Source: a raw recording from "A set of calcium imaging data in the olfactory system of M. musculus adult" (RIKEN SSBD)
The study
In vivo two-photon GCaMP imaging (Olympus FV1000) of sensory neuron cell bodies, their axon terminals in glomeruli, and mitral/tufted cells. The collection was made to compare activity during nasal airflow (natural breathing, artificial sniffing or continuous flow) and during odors at several dilutions.

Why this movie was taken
It is one trial of many, not chosen for its content. It films olfactory bulb mitral/tufted cells (dendrites in glomeruli, inferred); the GCaMP variant is not recorded. Odor 'Hex' (hexanoic acid or hexanal) 1:100 and continuous airflow instead of sniff pulses are inferred from file labels; the odor itself may be pulsed. Stimulus times are not recorded; onset near 54 s is inferred from other sampled trials of the series. Both panels show the same 509 x 24 µm strip. Top: fluorescence (gray), lightly smoothed. Bottom: dF/F against the 47-52 s mean, 4 µm blur: black no change, red +30%, yellow +80%, white +150% or more, blue -25%, cyan -50%. There are 207 frames, 0.106 s apart, each the mean of 3 scans, covering 47.0-68.8 s of a 76 s recording. No motion or bleaching correction; detector offset not subtracted, so dF/F values are approximate.

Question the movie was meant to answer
Does mitral/tufted cell calcium signal change around odor presentation under continuous airflow, and if so where, when and in which direction?

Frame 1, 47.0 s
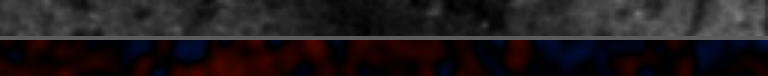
The strip crosses mitral and tufted cells, the output neurons of the olfactory bulb, most likely at the level where their apical dendrite tufts fill the glomeruli. There they normally receive glutamate from sensory axons that share one odorant receptor type, while periglomerular and short-axon cells inhibit both the axon terminals and the tufts. Depolarisation and spikes let calcium into the dendrites, so GCaMP reports excitation as a rise; inhibition can appear as a fall only if ongoing activity is holding calcium above its floor. Sensory neurons also respond to the mechanical force of air, and sniffing normally delivers that input in rhythmic bursts. Steady airflow should remove that rhythm, letting the trial ask how an odor, probably hexanal or hexanoic acid, shifts output activity on top of it.

At present the cells appear to be at rest or in low ongoing activity, before the inferred odor onset. GCaMP shows fine-textured neuropil in two brighter stretches separated by a dimmer one, which may be a gap between glomeruli or tissue shaded by a vessel. Departures from baseline are weak, patchy and of both signs, with a slight excess of rises; spontaneous calcium fluctuation, photon noise or small tissue movement could each produce them, and one frame cannot separate these.

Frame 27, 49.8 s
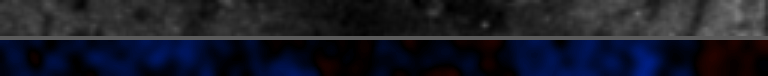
The mitral and tufted cells stay in fluctuating baseline activity, with no lasting rise or fall. GCaMP is now about 5% below its mean over much of both brighter stretches, but it has swung above and below that mean several times, so this dip is not yet inhibition.

The swings often cover tens of micrometres together, which makes independent photon noise an unlikely sole cause. Outside a narrow dark cleft near one end they are almost regular: the neuropil there peaks only 5-7% up, near 47.5, 48.4 and 49.1 s, and is rising again now. Neuropil just inside the cleft does not keep step, being up at 48.0 s while the outer side was down, and low now. If the cleft is a glomerular border, each side may follow its own shared sensory input and dendritic coupling. Breathing-linked input or bursting external tufted cells could set such a rhythm. Breathing movement could too, although the dark profiles stay in place. Any odor response must outlast or exceed these swings.

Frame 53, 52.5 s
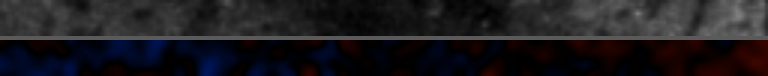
The mitral and tufted cells are still in fluctuating baseline activity, and no odor response has begun. At 50.2 s GCaMP rose weakly along both brighter stretches while the neuropil outside the cleft fell. By 51.6 s nearly the whole strip was slightly low, and now the far stretch is low while tissue around the cleft is slightly high. None of these states lasted.

The opposition across the cleft is not fixed: both sides were up at 50.7 s and both down at 51.6 s. That weakens the idea of two glomeruli held in steady antagonism, for example by lateral inhibition. The outer side instead keeps its own small rhythm, peaking near 49.9, 50.5, 51.2 and 52.0 s, about every 0.7 s, as expected if breathing-linked input or local bursting paces it. At 50.2 s a punctum beside the cleft brightened along with the inner neuropil, which a slight focal change or a brief calcium rise could each produce. Elsewhere the profiles stay in place and the fine texture brightens in proportion to the neuropil, so a general focal shift is not needed to explain the swings.

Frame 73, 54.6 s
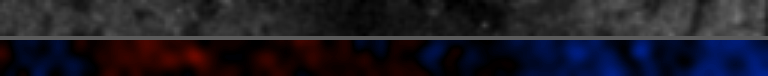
The mitral and tufted cells show no clear odor response yet, although the inferred onset near 54 s has passed. Since 54.3 s GCaMP has been slightly raised, by no more than about 6%, across much of the far stretch and into the dim gap, with the neuropil inside the cleft low and, by now, the outer side low too. This could be early mixed excitation and inhibition, but it is no stronger than earlier swings and must persist to count.

The two bright stretches sometimes seesaw: the cleft side was low at 53.6 s while the far stretch was slightly up, then both reversed by 53.9 s. The outer side keeps peaking about every 0.7 s, but the other regions do not hold a steady opposite phase to it, so one tilting movement of the whole field is a poor explanation. Separately timed, weak activity in different glomeruli is at least as likely. The punctum beside the cleft fades and returns more strongly than its surroundings, so a small local focal change may still be mixed in.

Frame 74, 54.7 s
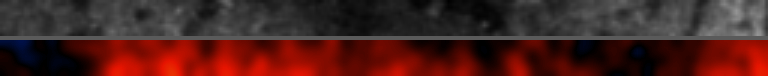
The mitral and tufted cells now show the first rise that stands out from the baseline swings, a probable start of the odor response. Within about 0.1 s, GCaMP climbed to roughly 30% above baseline in much of the far stretch, rose less in the dim gap, and swung from low to clearly high outside the cleft. Neuropil just inside the cleft only recovered to near baseline, and the extreme far end stayed slightly low.

Near-simultaneous onset across more than one region would fit a synchronised volley from odor-activated sensory axons, depolarising many tufts and opening calcium channels. The weaker regions may belong to glomeruli with less input or more inhibition, which the frame cannot distinguish.

Movement alone is less convincing here: both bright stretches rise instead of seesawing, and the cleft barely shifts. A focal shift could still contribute, so persistence over the next frames is the key test.

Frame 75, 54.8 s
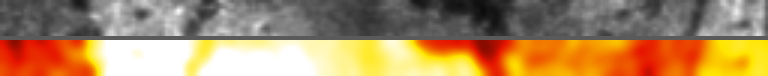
The mitral and tufted cells are now strongly excited, almost certainly by the odor. Within about 0.1 s GCaMP climbs from roughly 30% to 150% or more above baseline through most of the far stretch. Dark profiles there keep their positions while the neuropil around them brightens, and every region rises together, so movement can no longer be the main cause.

Such a steep rise suggests synchronous sensory glutamate release driving many tufts to depolarise and spike, probably amplified by dendritic coupling within glomeruli. The half of the dim gap next to the far stretch rises almost as strongly, by about 100-140%. Its rise does not fade steadily with distance, as scattered light should, so it probably holds responding tufts that are simply dim at rest. The response drops abruptly to about 30-40% at the extreme far end, as expected at a glomerular border. A narrow, weaker seam following a dark line splits the strongest zone, perhaps separating two glomeruli or marking unlabelled tissue.

Neuropil outside the cleft reaches about 80%, exceeding the inner side, so input or inhibition probably differs across it. No region shows net suppression.

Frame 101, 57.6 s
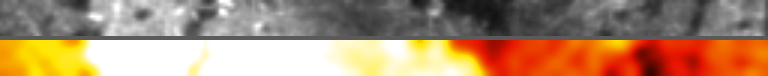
The odor response is now a train of excitation pulses. Since the first peak near 55.1 s, GCaMP has risen and fallen about every 0.6 s in every region, with crests near 55.6, 56.2, 56.8 and 57.5 s, and it is falling from the last of these now. That is the artificial-sniff period used in this series, so the odor probably arrives in pulses even though the airflow is continuous, and each pulse drives a fresh volley of sensory glutamate.

The far stretch and most of the dim gap stay so strongly excited that they rarely drop below 100% between pulses. The extreme far end passes 90% by 55.0 s, less than 0.1 s behind its neighbour at half-rise, then swings between about 50 and 105%. Inside the cleft the first pulse is the largest, at about 100%; later crests reach 50-70% and the troughs 15-40%. Small spots there dip to or just below baseline only in the troughs, so they are not lasting suppression.

Outside the cleft, GCaMP crests about 0.3 s later, when the other regions are low, and declines from about 100% to 45-60%. Delayed input or inhibition during each pulse of its neighbours could set that opposite phase, and adaptation the decline. The profiles stay in place through the cycles, so movement does not explain them. The seam rises with both flanks, giving little support for two functionally separate glomeruli.

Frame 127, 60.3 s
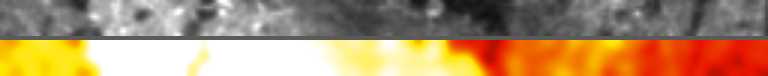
The mitral and tufted cells still follow the pulses more than 5 s after onset, with crests near 58.0, 58.6, 59.2 and 59.8 s and another arriving now. In the far stretch GCaMP exceeds 150% over baseline at each crest and sinks to roughly 115-150% in each trough, so renewed sensory glutamate release probably sustains the response, with little net adaptation at the crests.

Between pulses the extreme far end falls from 80-90% to about 50%, and neuropil inside the cleft from 50-55% to only about 10%. Calcium there is largely cleared within each cycle, while the far stretch keeps much of its rise, so stronger input, slower clearance or indicator near its ceiling may hold it up. The low states at 57.8, 58.3, 59.0, 59.5 and 60.1 s recur too regularly to be chance slips out of focus.

Outside the cleft, the phase stays opposite: GCaMP there is highest, at 45-55%, when its neighbours are lowest. Its crests and troughs both drift down, the troughs to about 25%, consistent with local adaptation or growing inhibition. No lasting suppression appears.

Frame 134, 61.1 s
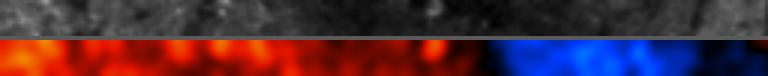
The mitral and tufted cells abruptly lose their odor-driven excitation, and those inside the cleft drop below baseline. The last pulse crests near 60.5 s, with the far stretch still at 150% or more. GCaMP there falls to about 100% by 60.8 s, as after earlier pulses, but the crest due near 61.0 s does not come, and 20-30% remains now. Sensory drive has probably ended, with calcium clearance and indicator unbinding setting the decay; a surge of inhibition could add to it. Odor offset is plausible but unmarked.

Inside the cleft, GCaMP crosses baseline near 60.8 s and deepens to roughly 25% below it. Loss of tonic drive, or periglomerular or other inhibition, probably silences ongoing activity there. Outside the cleft, the neuropil makes one more of its late crests, about 43% at 60.7-60.8 s, then falls to slightly below baseline.

The extreme far end departs from its neighbour: GCaMP recovers slightly to about 45% at 60.9-61.0 s and is now the highest in the strip, as if a weak last input or local firing continued there. Dark profiles and puncta stay in place, so sideways movement cannot explain the collapse.

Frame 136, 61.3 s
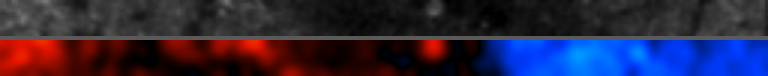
The mitral and tufted cells are losing their remaining excitation, and the suppression now spans the cleft. Outside it, GCaMP drops in two successive steps from just below baseline to about 25% below within 0.2 s. Inside, it was already low and deepens only slightly, to roughly 30-35% below, so the outer side follows the inner by a few tenths of a second. Loss of tonic excitation or post-odor inhibition could silence ongoing firing on both sides. The fall is no steeper than the drops between odor pulses, so calcium clearance and indicator unbinding are fast enough to follow it, and the cleft stays sharp and in place.

The far stretch drops more gently, with patches already at baseline. About 20-30% remains at its extreme end, now among the highest although its odor response was weaker, and in a round profile in the dim gap. Their later decay suggests lingering input or slower calcium clearance, and makes light spilling from the once-strongest zone an unlikely source of the end's remaining signal.

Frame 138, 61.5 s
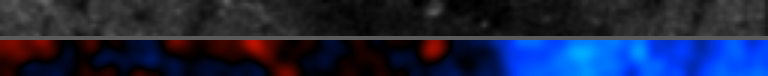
The mitral and tufted cells of the far stretch have almost completely lost their odor-driven calcium rise, while suppression on both sides of the cleft holds steady. In the far stretch GCaMP now hovers around baseline, with weak patches of both signs, so residual calcium is clearing and no strong undershoot has followed yet. The extreme far end falls from about 20% to near baseline in 0.2 s, so its decay was delayed by about 0.3 s rather than slow, perhaps because its input or firing outlasted its neighbour's. The round profile in the dim gap declines more slowly, to about 10-20%.

Across the cleft GCaMP stays about 25-35% below baseline, apparently at a plateau, as expected if ongoing firing is largely silenced. The suppression ends abruptly at the dim gap and does not spread, which favours glomerulus-specific inhibition or loss of drive. In other work on these cells, calcium falls below baseline were usually matched by a drop in glutamate input, which favours lost drive [PMC8059884]. A sharp punctum near that edge argues against gross defocus there, but regional tilt remains possible.

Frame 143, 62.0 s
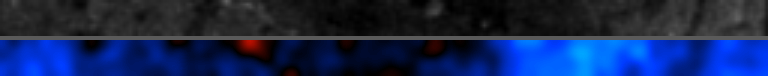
The mitral and tufted cells at the extreme far end now pass from leftover excitation into suppression, the second area to do so. GCaMP there falls steadily from just above baseline to about 20% below in 0.5 s, with the drop stopping sharply at a dark gap that stays in place. This end also lost its odor signal about 0.3 s after the far stretch, so it probably belongs to a separate glomerulus where ongoing firing is now silenced by inhibition or by loss of sensory drive.

The rest of the far stretch, once the most excited, sinks only to about 5-10% below baseline. Slow residual calcium or weaker inhibition could mask an undershoot there. One small bright profile stays about 20% up, while the round one in the dim gap fades to near baseline.

Inside the cleft, suppression holds at about 25-35%, now for nearly a second, which favours real silencing over a passing focal shift. Outside it, GCaMP partly recovers by 61.8-61.9 s and dips again, no more than a baseline-sized swing.

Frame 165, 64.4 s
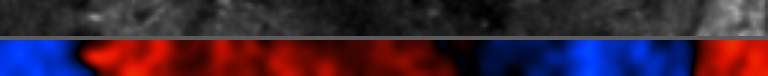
The mitral and tufted cells now split into two lastingly suppressed regions and others whose activity rebounds in a rhythm. At the extreme far end, GCaMP stays about 25% below baseline for 2 s, easing slightly since 64.2 s. Inside the cleft the deficit shrinks from about 27% to 14%, with the core still 22% down. This persistence, through swings next door, supports real silencing by inhibition or lost drive.

Outside the cleft, GCaMP swings repeatedly, in crests of growing size: barely above baseline at 62.5 s, about 17% at 63.3 s and 30-40% at 64.3 s. The suppression that spanned the cleft at 61.3 s was therefore transient on that side. The main far stretch follows about 0.1 s behind, with weak crests and then a climb to about 20-40% above baseline now. Both rises stop sharply at the dark gap and the cleft, as expected if separate glomeruli receive renewed sensory input or release from inhibition. The fine texture brightens in proportion to the neuropil and the profiles stay in place, so a focal change is not the simplest explanation. Crests this brief show intermittent activity, not a sustained rebound.

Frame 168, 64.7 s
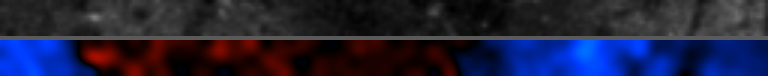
The mitral and tufted cells do not sustain the apparent rebound, least of all outside the cleft. There, GCaMP falls in nearly equal steps from about 30% above baseline to about 10% below within 0.3 s. The fall runs straight through baseline, so it is not only clearance of calcium left from a burst: ongoing firing probably pauses or is silenced again after each crest. The outer side keeps the same pattern of texture as it dims and the cleft stays in place, so movement through focus is not needed, although a small contribution cannot be excluded.

The far stretch behaves differently: its rise holds for about 0.2 s, then shrinks to under 10% with patches at baseline. The punctum beside the dark gap briefly strengthens, then dims with its surroundings. The rise seen at 64.4 s is therefore one crest of a recurring swing and not a lasting rebound excitation.

Suppression remains at about 20-25% at the extreme far end, and deepens slightly inside the cleft, spreading a little toward the dim gap. Its survival through another swing still favours lasting inhibition or lost drive in those two regions.

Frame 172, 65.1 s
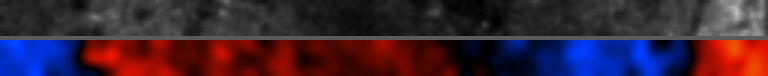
The mitral and tufted cells outside the cleft become active again, probably in another brief burst. GCaMP there holds about 10-15% below baseline until 64.8 s, then climbs to roughly 30-50% above by 65.1 s, matching its crest near 64.3 s and exceeding that near 63.3 s. The crests now return about every 0.8 s, close to the small rhythm this side showed before the odor but larger. Intermittent sensory input, perhaps linked to breathing, release from inhibition or bursting of external tufted cells could all produce this.

The far stretch first sinks to about baseline, then recovers to 20-30% above about 0.1 s after the outer side begins rising. That lag argues against one shift of the whole field. Puncta in the far stretch dim and return with their surroundings while keeping their places, as expected if the same processes share the calcium change.

The extreme far end stays about 20% below baseline. Suppression inside the cleft eases toward the dim gap but persists in its core, so the silencing remains region-specific.

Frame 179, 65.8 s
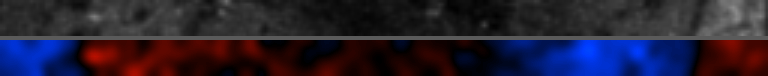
The mitral and tufted cells outside the cleft end their brief activation, and a weaker one is starting. GCaMP there falls from about 30-50% above baseline at 65.1 s to slightly below by 65.6 s, then returns to about 10% above, roughly 0.8 s after the last crest. The signal crosses baseline without slowing, so calcium clearance after a burst is not the whole explanation; a pause in firing or returning inhibition probably adds to it.

The far stretch again lags: its part near the dark gap strengthens to about 20-30% until 65.3-65.4 s, while the outer side is already fading, and only then drops to about 10%. That repeated lag of 0.1-0.3 s fits separately timed glomerular activity, although uneven tissue movement could also produce it. One small patch beside the gap stays somewhat higher, suggesting locally persistent activity or calcium.

Inside the cleft, suppression barely wavers, with the core 20-24% below baseline, while the extreme far end creeps from about 19% to 16% down. Both therefore remain silenced through another swing next door.

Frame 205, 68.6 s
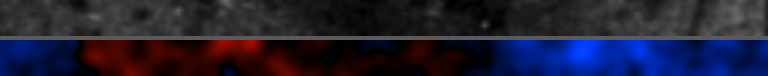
The mitral and tufted cells inside the cleft remain suppressed, while those at the extreme far end recover. GCaMP in the inner core stays about 20% below baseline apart from a brief easing at 68.2 s, more than 7 s after the excitation collapsed. At the far end the deficit shrinks unevenly from about 16% to 7%, probably as inhibition wanes or tonic sensory drive returns.

Outside the cleft the crests continue about every 0.8 s, near 66.0, 66.7, 67.5 and 68.3 s, but shrink to about 5-15% above baseline, so the stronger activation near 65.1 s did not build further. The far stretch keeps following by about 0.1 s, reaching about 20-40% at 66.8 and 67.6 s and touching baseline at 67.2 s. The repeated order, outer side first, fits rhythmic input reaching separate glomeruli at slightly different times; since the swings keep their texture and the profiles stay in place, movement is a weaker explanation.

Overall, the odor probably excited every region in pulses, then left suppression that outlasted it in two.

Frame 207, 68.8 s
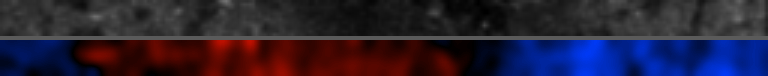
The mitral and tufted cells have not returned to a uniform resting state by the end of the movie, but this last 0.2 s adds no clear event. GCaMP in the half of the dim gap next to the far stretch rises from near baseline to about 10% above, joining the mildly raised far stretch, while tissue outside the cleft sinks to about 15% below. The outer fall is the down phase of its 0.8 s swing and no larger than earlier ones, so it is not new lasting inhibition.

Inside the cleft, the core stays about 20% below baseline, now about 8 s after the excitation collapsed, probably through lasting inhibition or reduced tonic sensory drive. The extreme far end is only about 6% down, so its recovery holds and is nearly complete.

Under presumed steady airflow, the odor therefore probably evoked about 6 s of pulsed excitation, strongest in the far stretch and the adjoining dim gap, followed by region-specific suppression. Its cause, and whether the core later recovers, remain unresolved.

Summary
Mitral and tufted cells receive glutamate from odor-activated sensory axons in the glomeruli, while local interneurons inhibit them; GCaMP reports the resulting dendritic calcium. From 47.0 to 54.6 s the cells showed only weak fluctuations, with a small rhythm of about 0.7 s outside the cleft. At 54.7-54.8 s excitation rose steeply everywhere, passing 150% above baseline in most of the far stretch and soon in the adjoining dim gap. For about 6 s the response pulsed every 0.6 s, in opposite phase outside the cleft, so the odor probably arrived in pulses. The crests held in the far stretch and shrank around the cleft. After the last crest near 60.5 s the excitation collapsed, probably because the pulses ended. Cells inside the cleft fell 25-35% below baseline and their core was still 20% down at 68.8 s. The extreme far end followed by 62.0 s and had mostly recovered by the end. The outer side, with the far stretch about 0.1 s behind, then swung about every 0.8 s without lasting suppression.

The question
Largely yes. Calcium signal changes near the inferred odor onset, first upward: frames at 54.7-54.8 s show the rise, and those to 60.5 s show pulsed excitation in every region, strongest in the far stretch and dim gap. After the collapse at 60.8-61.3 s the direction depends on region: frames at 61.3, 64.7 and 68.8 s show lasting decreases inside the cleft, and those from 62.0 s show them at the extreme far end. The main far stretch returns to near or slightly above baseline. A second continuous-airflow trial of the series repeats this sequence closely, including both suppressions. Two periodic-airflow trials differ: the outer side is brighter at rest and shows no odor rise, the inner side shows no comparable lasting undershoot, and the far stretch keeps firing to the air pulses after the odor. With so few trials, no odor-free trial and no stimulus times, the movie cannot prove that odor caused the changes, give exact latencies, or credit the differences to airflow alone.

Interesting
1. Suppression lasts about 8 s inside the cleft, longer than the excitation. It returns in the second continuous-airflow trial but not in the periodic ones, so it may depend on the resting drive that each airflow sets. Interneuron inhibition or reduced tonic sensory drive could silence ongoing firing; elsewhere, calcium falls in these cells usually came with reduced glutamate input [PMC8059884]. I am confident of the persistence, not of the cause. Glutamate imaging, local GABA receptor block and longer recordings would test it.

2. The outer side pulses in opposite phase to its neighbours during the odor, cresting about 0.3 s later. Delayed input or inhibition driven by each neighbouring pulse could do this. Confidence in the timing is high, in the mechanism low. Varying the pulse interval would help: a fixed delay points to slow input, a preserved opposition to inhibition.

3. The outer side has its own rhythm of 0.7-0.8 s, before and after the odor. In the periodic-airflow trials it follows the 0.6 s air pulses instead, and the tissue shows no matching shift or blur, so it is probably activity more than movement. Breathing-linked input or external tufted cell bursting could pace it. Recording respiration and a calcium-insensitive fluorophore alongside GCaMP would separate these.

4. The extreme far end starts with its neighbour to within 0.1 s but decays about 0.3 s later, then undershoots, with a sharp edge at the dark gap. It is probably a separate glomerulus. Mapping glomerular borders with several odors would test this.

